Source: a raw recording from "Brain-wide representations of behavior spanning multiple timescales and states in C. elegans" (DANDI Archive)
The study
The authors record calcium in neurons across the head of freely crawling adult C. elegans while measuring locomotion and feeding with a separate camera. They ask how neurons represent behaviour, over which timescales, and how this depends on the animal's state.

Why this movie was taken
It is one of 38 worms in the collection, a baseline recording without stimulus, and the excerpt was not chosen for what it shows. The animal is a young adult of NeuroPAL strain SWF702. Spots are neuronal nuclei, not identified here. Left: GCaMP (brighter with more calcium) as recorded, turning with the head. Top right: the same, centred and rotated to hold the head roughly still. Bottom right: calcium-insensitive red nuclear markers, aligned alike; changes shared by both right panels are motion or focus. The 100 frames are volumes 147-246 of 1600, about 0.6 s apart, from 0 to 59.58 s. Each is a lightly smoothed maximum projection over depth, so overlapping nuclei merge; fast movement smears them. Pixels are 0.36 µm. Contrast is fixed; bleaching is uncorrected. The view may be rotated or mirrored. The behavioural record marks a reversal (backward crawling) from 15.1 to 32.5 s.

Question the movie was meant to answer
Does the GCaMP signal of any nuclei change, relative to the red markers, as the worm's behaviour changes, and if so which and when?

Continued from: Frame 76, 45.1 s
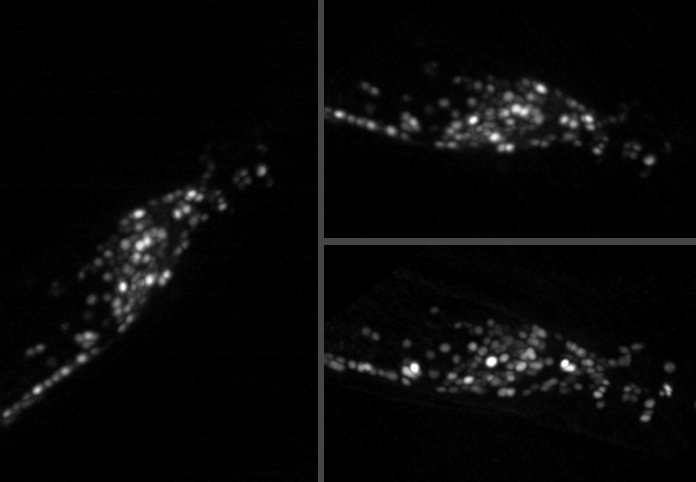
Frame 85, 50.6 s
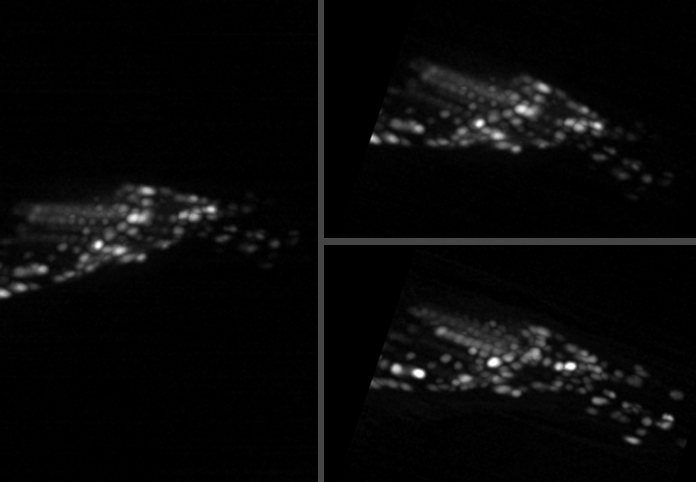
The worm carries one forward-type bending cycle through its neck, and the two ventral neurons keep fading, so renewed ventral bending does not bring back their reversal-associated calcium. The neck curves dorsally at 45.7 s and straightens by 46.9 s. The nose then tips ventrally and folds deeply by 49.3 s, and by 50.6 s the whole neck has turned the same way. This nose-first order suggests a wave travelling tailward, probably driven by successive ventral muscle contraction. At 50.6 s, beaded streaks affect only some posterior nuclei, in both channels, so a brief lengthwise shift probably occurred while their depth was being scanned.

The dorsal-edge neuron and the posterior neuron keep high GCaMP across these postures. Both were low in the reversal, so steady expression alone cannot explain them; sustained forward-related activity fits. The neuron beside the ventral pair also stays bright apart from a smeared volume at 48.7 s, which supports a similar role. A nose neuron, bright at 45.1 s, fades while red nuclei there persist; smearing limits this.

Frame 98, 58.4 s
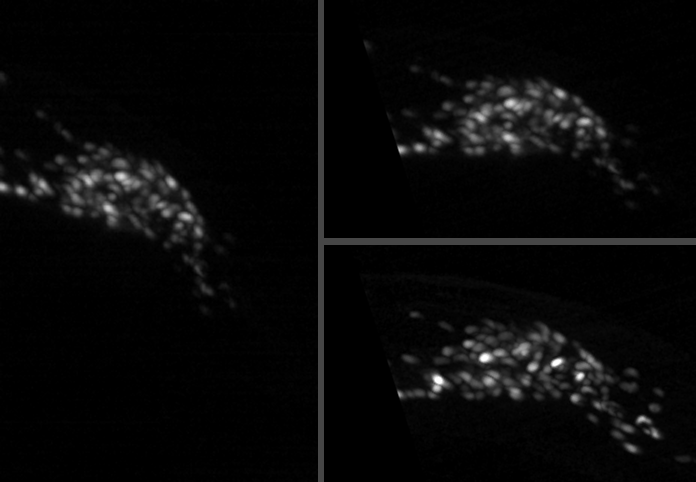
The worm completes another dorsal-to-ventral bending cycle while its two reversal-linked ventral neurons settle near their pre-reversal calcium level, reached by about 53 s, some 20 s after the reversal ended. The neck turns dorsally to 54.2 s, then swings back; presumed nerve-cord nuclei smear across the body axis in both channels at 56.0 s, so the rear of the neck is moving sideways. The nose folds ventrally by 57.2 s and the bend spreads back by 58.4 s, probably as opposing neck muscles alternate.

The posterior neuron and the dorsal-edge neuron keep high GCaMP through 57.2 s, in opposite neck postures, so neither simply follows bending. The neuron beside the former ventral pair also stays bright over modest red, consistent with activity sustained through forward crawling. The posterior neuron is less prominent at 58.4 s, but nuclei are elongated and crowded in both channels and the presumed nerve-ring gap fills in, so this single volume does not establish a calcium fall.

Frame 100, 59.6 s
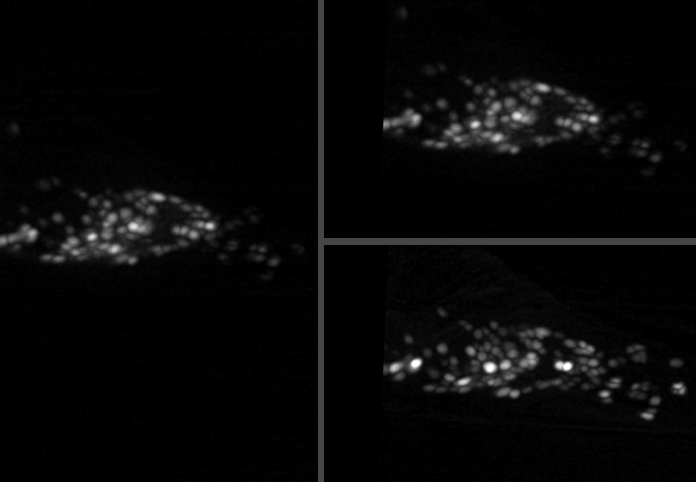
The worm releases its ventral head bend and extends the neck, still in its recorded forward state, probably as ventral muscles relax and dorsal ones contract. Most of the unfolding is done by 59.0 s. By 59.6 s the head is nearly straight, and the nuclei are round with the presumed nerve-ring gap reopened in both channels.

With the ganglia resolved again, the posterior neuron is clearly bright, so its dip at 58.4 s was mostly crowding. The dorsal-edge neuron and the neuron beside the ventral pair also stay bright over modest red.

Over the whole minute, two sets of neurons change in opposite directions. The posterior and dorsal-edge neurons are bright in forward crawling, dim from reversal onset and recover after it. The ventral pair, joined by neurons in the cluster just behind the gap, brightens from early in the reversal, peaks late and decays over about 20 s without a matching red change. Later ventral bends did not revive the pair. This favours a link to direction of travel or the reversal's aftermath over head bending, though one reversal cannot prove it.

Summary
The worm's head circuit links sensory neurons, interneurons and motor neurons around the nerve ring, and drives neck muscles through opposing contractions that bend the head and help steer crawling. GCaMP reports calcium in these neurons with a lag, so it follows activity loosely. Before 15 s the worm crawled forward and flexed its neck with a posterior neuron and a dorsal-edge neuron bright. When the recorded reversal began (15.1-32.5 s), the posterior neuron dimmed within about 2 s and the dorsal-edge neuron over about 4 s. A pair of ventral neurons just behind the presumed ring began to brighten by about 19 s and climbed steadily to a plateau from about 28 s. Neurons in the cluster behind the gap rose with them, and a second dorsal neuron rose at about 20.5 s and dimmed from 27.7 s. Neck curvature appeared at the rear before the head around 23-24 s, and the reversal ended with a ventral bend and a swing to a dorsal one. In the forward run that followed, the posterior neuron returned by about 37 s and the dorsal-edge one by 42-43 s, while the ventral pair faded gradually, reaching its starting level only at about 53 s. Forward-type bending, nose first around 49-50 s and 57-58 s, did not revive it.

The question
Yes. Several nuclei change GCaMP relative to red with the direction of crawling. The posterior neuron loses more than half of its GCaMP at onset, and the dorsal-edge neuron about half over the reversal; both recover afterward. The ventral pair rises at least 2.5-fold relative to red (its peak exceeds the measurable range) and the cluster behind the gap about 1.6-fold; both return to baseline. A neuron beside the ventral pair is about 1.5 times brighter from 43 s on than before or during the reversal. Red at these places changes far less, and the differences hold in volumes with round nuclei, so motion or focus does not readily explain them. The posterior neuron switches closest to the behaviour; the others build and fade over many seconds, partly from reporter kinetics. One reversal cannot separate direction from turning, slow state or coincidence, and overlapping nuclei make the cluster's cell count uncertain.

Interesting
1. The ventral pair rises soon after onset, peaks near the end and decays slowly. AVA neurons show this time course in other recordings (PMC8439659), but these cells are not identified and may be another reversal- or turn-related class. The change is well supported; the role is a guess. NeuroPAL colours, traces aligned to many reversals with and without turns, and silencing the pair would test it.

2. The posterior and dorsal-edge neurons may be forward-promoting. The dorsal one resembles RID, a dorsal-ganglion neuron that is low in reversals, takes about 10 s to rise afterward and helps sustain forward runs (PMC5120884). Confidence is high for the fall and recovery, low for the identity. NeuroPAL colours and ablation would test it.

3. In the behavioural record, feeding falls from 1.1-1.6 pumps/s before about 18 s to none at 24-30 s and is back near 1 only after 42 s. Pumping may be suppressed by the same reversal state as the forward-bright neurons, or the two may coincide by chance. Confidence is low with one event; many reversals and recordings with the ventral pair silenced would tell.

4. A neuron near the nose was bright at 18-20 s, then faded, and a nose neuron was bright again at about 40-45 s. This could reflect sensory input, head movement or feeding. Confidence is low, and it may not be one cell. Identification, alignment to head-bend records and recordings in sensory mutants would distinguish these.

